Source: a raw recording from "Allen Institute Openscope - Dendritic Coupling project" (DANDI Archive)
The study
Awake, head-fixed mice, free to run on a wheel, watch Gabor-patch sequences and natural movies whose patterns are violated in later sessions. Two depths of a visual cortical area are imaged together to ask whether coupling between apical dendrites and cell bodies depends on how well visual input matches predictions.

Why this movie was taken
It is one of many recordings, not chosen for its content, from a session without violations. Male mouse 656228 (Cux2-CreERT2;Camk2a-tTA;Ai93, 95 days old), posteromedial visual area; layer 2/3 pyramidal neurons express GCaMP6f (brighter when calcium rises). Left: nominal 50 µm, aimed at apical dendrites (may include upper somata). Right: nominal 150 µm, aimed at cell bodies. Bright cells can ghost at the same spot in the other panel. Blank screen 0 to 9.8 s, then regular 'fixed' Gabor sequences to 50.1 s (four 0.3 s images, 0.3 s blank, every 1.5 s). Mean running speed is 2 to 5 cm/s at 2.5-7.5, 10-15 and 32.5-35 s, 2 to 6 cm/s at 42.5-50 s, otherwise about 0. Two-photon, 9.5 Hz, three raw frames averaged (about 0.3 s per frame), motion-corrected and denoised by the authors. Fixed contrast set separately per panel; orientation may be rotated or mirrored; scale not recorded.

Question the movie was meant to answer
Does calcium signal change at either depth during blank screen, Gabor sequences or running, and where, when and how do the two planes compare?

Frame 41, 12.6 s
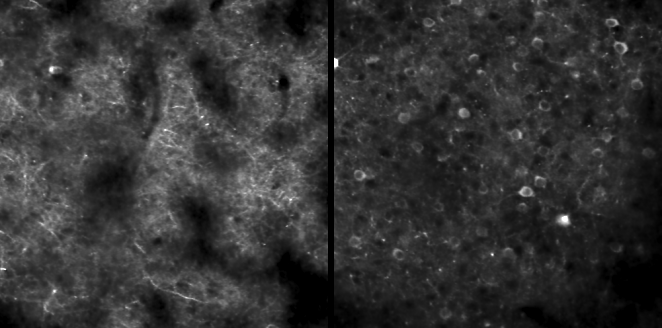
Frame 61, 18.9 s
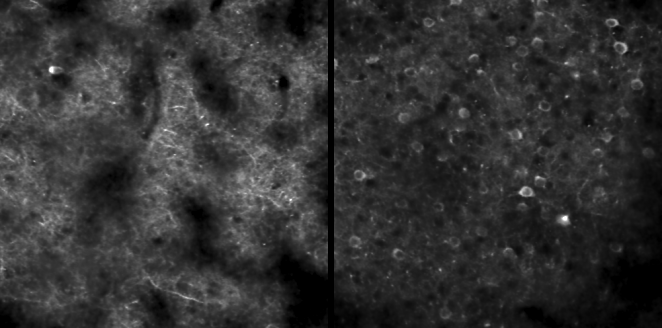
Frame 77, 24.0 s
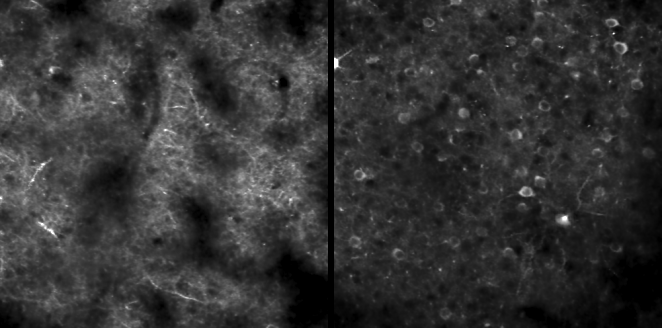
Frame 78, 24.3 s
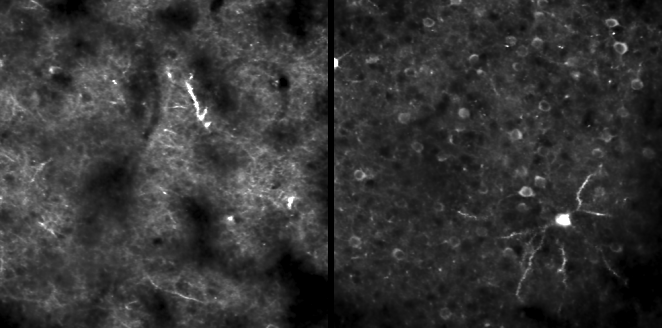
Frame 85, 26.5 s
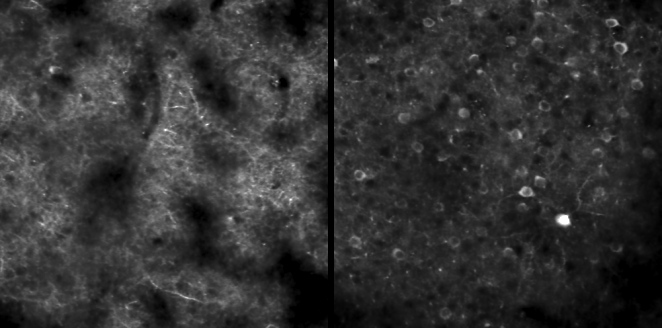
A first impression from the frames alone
Edge-soma events during Gabors start at a similar phase of the 1.5 s sequence. Assuming the first sequence starts at 9.8 s and repeats exactly every 1.5 s, event onsets noted at 11.7, 23.6, 29.9, 32.8 and 43.5 s fall about 0.4, 0.3, 0.6, 0.5 and 0.7 s into the cycle, near the second or third image. Events are rare, so a cell answering only a few repeats would leave no visible population rhythm. Unreliable, image-specific drive gated by state is possible (inference). The sample is five post hoc events with 0.3 s resolution, and the same cell also fired during the blank screen, so vision is not required.

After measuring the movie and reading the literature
Five cell flashes show no proven stimulus timing
A cell body at the edge of the picture really does flash five times during the patterned images, but its flashes start over about half of the repeating sequence, which five random flashes would often do as well.

The tests this claim needs came first: circular statistics with a jitter control, a replicate, and the full-session trace with stimulus timestamps. The first two failed to support it; the third cannot be run here.

A pyramidal cell at the left edge of the deep plane fires five strong calcium events during the Gabor period, in 5 of about 27 sequences, and two on the blank screen. The question was whether the five start at one preferred moment of the 1.5 s cycle.

The tight cluster holds only with the reader's hand-read times (R=0.83, p=0.02). Interpolating the rise gives starts from 0.06 to 0.62 s (R=0.62, p=0.14; jitter control p=0.15). The steepest frame gives 0.33 to 1.00 s (p=0.29) and the first rising frame spreads to 1.34 s (p=0.42). The soma clips at its peaks, but its unclipped ghost in the shallow plane agrees (p=0.14). Moving each onset by one frame lets random events look as clustered as the reader's in 27% of draws; three-frame averaging makes such shifts likely.

In the one replicate, the same branches in this mouse's second Gabor block, nine events show no preference (p=0.41). In the main movie 1 of 22 testable sites is phase-locked, as chance predicts, although the test flags 32 of 162 sites (7.9 expected) in another animal and recovers about 70% of simulated locked cells.

Several numbers lean the other way. Five events detect a 0.2 s jitter in only 47% of simulations. A cycle of 1.505 s would raise R to 0.72. One branch threshold gives p=0.043 and pooled branches p=0.09. Main-movie rises bunch near 0.97 s (p=0.017), but a natural-movie control with no such cycle reaches R=0.20 against 0.25. A loose preference therefore remains possible, at about 20%.

Running does not explain the events measurably: 3 of 5 fall in running bins (p=0.25).

The branches rise with 7 of 7 strong soma events but also once, at 6.3-6.9 s, when soma and ghost do not. They may belong to another co-active cell, or this may be a dendrite-only event; this is untested.

I conclude ordinary sparse firing, about 72% likely, for this one cell only. The nearest opened paper, PMC10192216, shows by caption consistent sequence responses in selected cells, so even a true preference would be a familiar kind of response. No paper on this dandiset was found.

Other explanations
(a) Loose, unreliable image-specific drive (about 20%). For: 5 of 5 starts within about half the cycle under two rules; locked sites exist in another Gabor movie. Against: p=0.14 at best; 0 of 1 replicate; answers at most 5 of about 27 sequences.

(b) State or running drive (contributor, about 25%, not exclusive). 3 of 5 Gabor events and 4 of 7 strong events fall in running bins covering 38% and 41% of the time; circular-shift p=0.25 and 0.26. Not shown.

(c) Population rhythm (about 5%). Main-movie rises pool near 0.97 s (R=0.25, cycle-shift p=0.017, one of five movies, uncorrected). The natural-movie control, with no 1.5 s cycle, gives R=0.20 (p=0.14; left panel alone p=0.046) and the second Gabor movie of this mouse 0.06 (p=0.87).

(d) Processing. Three-frame averaging, denoising and clipping cannot create these large events but can move an onset by one frame, enough to make or undo the tight cluster. The 50 s excerpt limits n to five.

(e) The two branches belong to another, co-active cell (about 45%; inference). For: the 6.6 s event without soma; over 100 px lateral distance. Against: rise with 7 of 7 soma events. The shallow fragment at (7,100), which also stays flat at 6.6 s, does not decide it, because it is also flat in 2 of 7 soma events (23.6 and 29.6 s). A dendrite-only event fits too.

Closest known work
PMC10192216 (opened, passages and validation section) is nearest. Same: 1.5 s Gabor sequences, L2/3 somata and apical dendrites, selected ROIs with consistent sequence responses. Differs: other mice and recordings, about 34 min of Gabors. Left as new here: nothing established.
PMC10860604 (opened, passages). Same stimulus family, mean orientation random per sequence, so orientation-selective cells could answer only some repeats (inference; whether this holds in the 'fixed' block is unknown). No phase test of rare events seen in the passages read.
PMC8967903 (opened, passages). Higher single-neuron reliability during running in Allen recordings; gratings, no sequences.
PMC6974354 (opened, passages). High, asymmetric soma-tuft coupling in V1 layer 5 with compartment-specific events; bears on the 6.6 s branch event, other layer and area.
PMC6821494, PMC7018721, PMC7132908 (abstracts only). Mostly global dendritic events; sparse, variable visual responses.

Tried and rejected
- Shared event frames in the two Gabor movies of this mouse (95, 116, 130, 139) suggested locking to sequence number. Lag-0 correlation was not special (0.12, rank 16 of 128, and 0.13, rank 15). Over all matched sites lag 0 ranked fairly high (0.040, rank 8 of 128), but as high in the natural-movie recording (0.047, rank 2), so it is not evidence of a stimulus effect; its cause is unexplained.
- Deep edge signal in rec_15984946 as soma proxy: 10-12 small events, p=0.21-0.56.
- Population rhythm: see rivals.
- A first trace used 0.313 s frames; phases use 0.315 s. One script failed and was rewritten.
- Not possible here: full-session phase histogram with stimulus timestamps and 9.5 Hz traces.

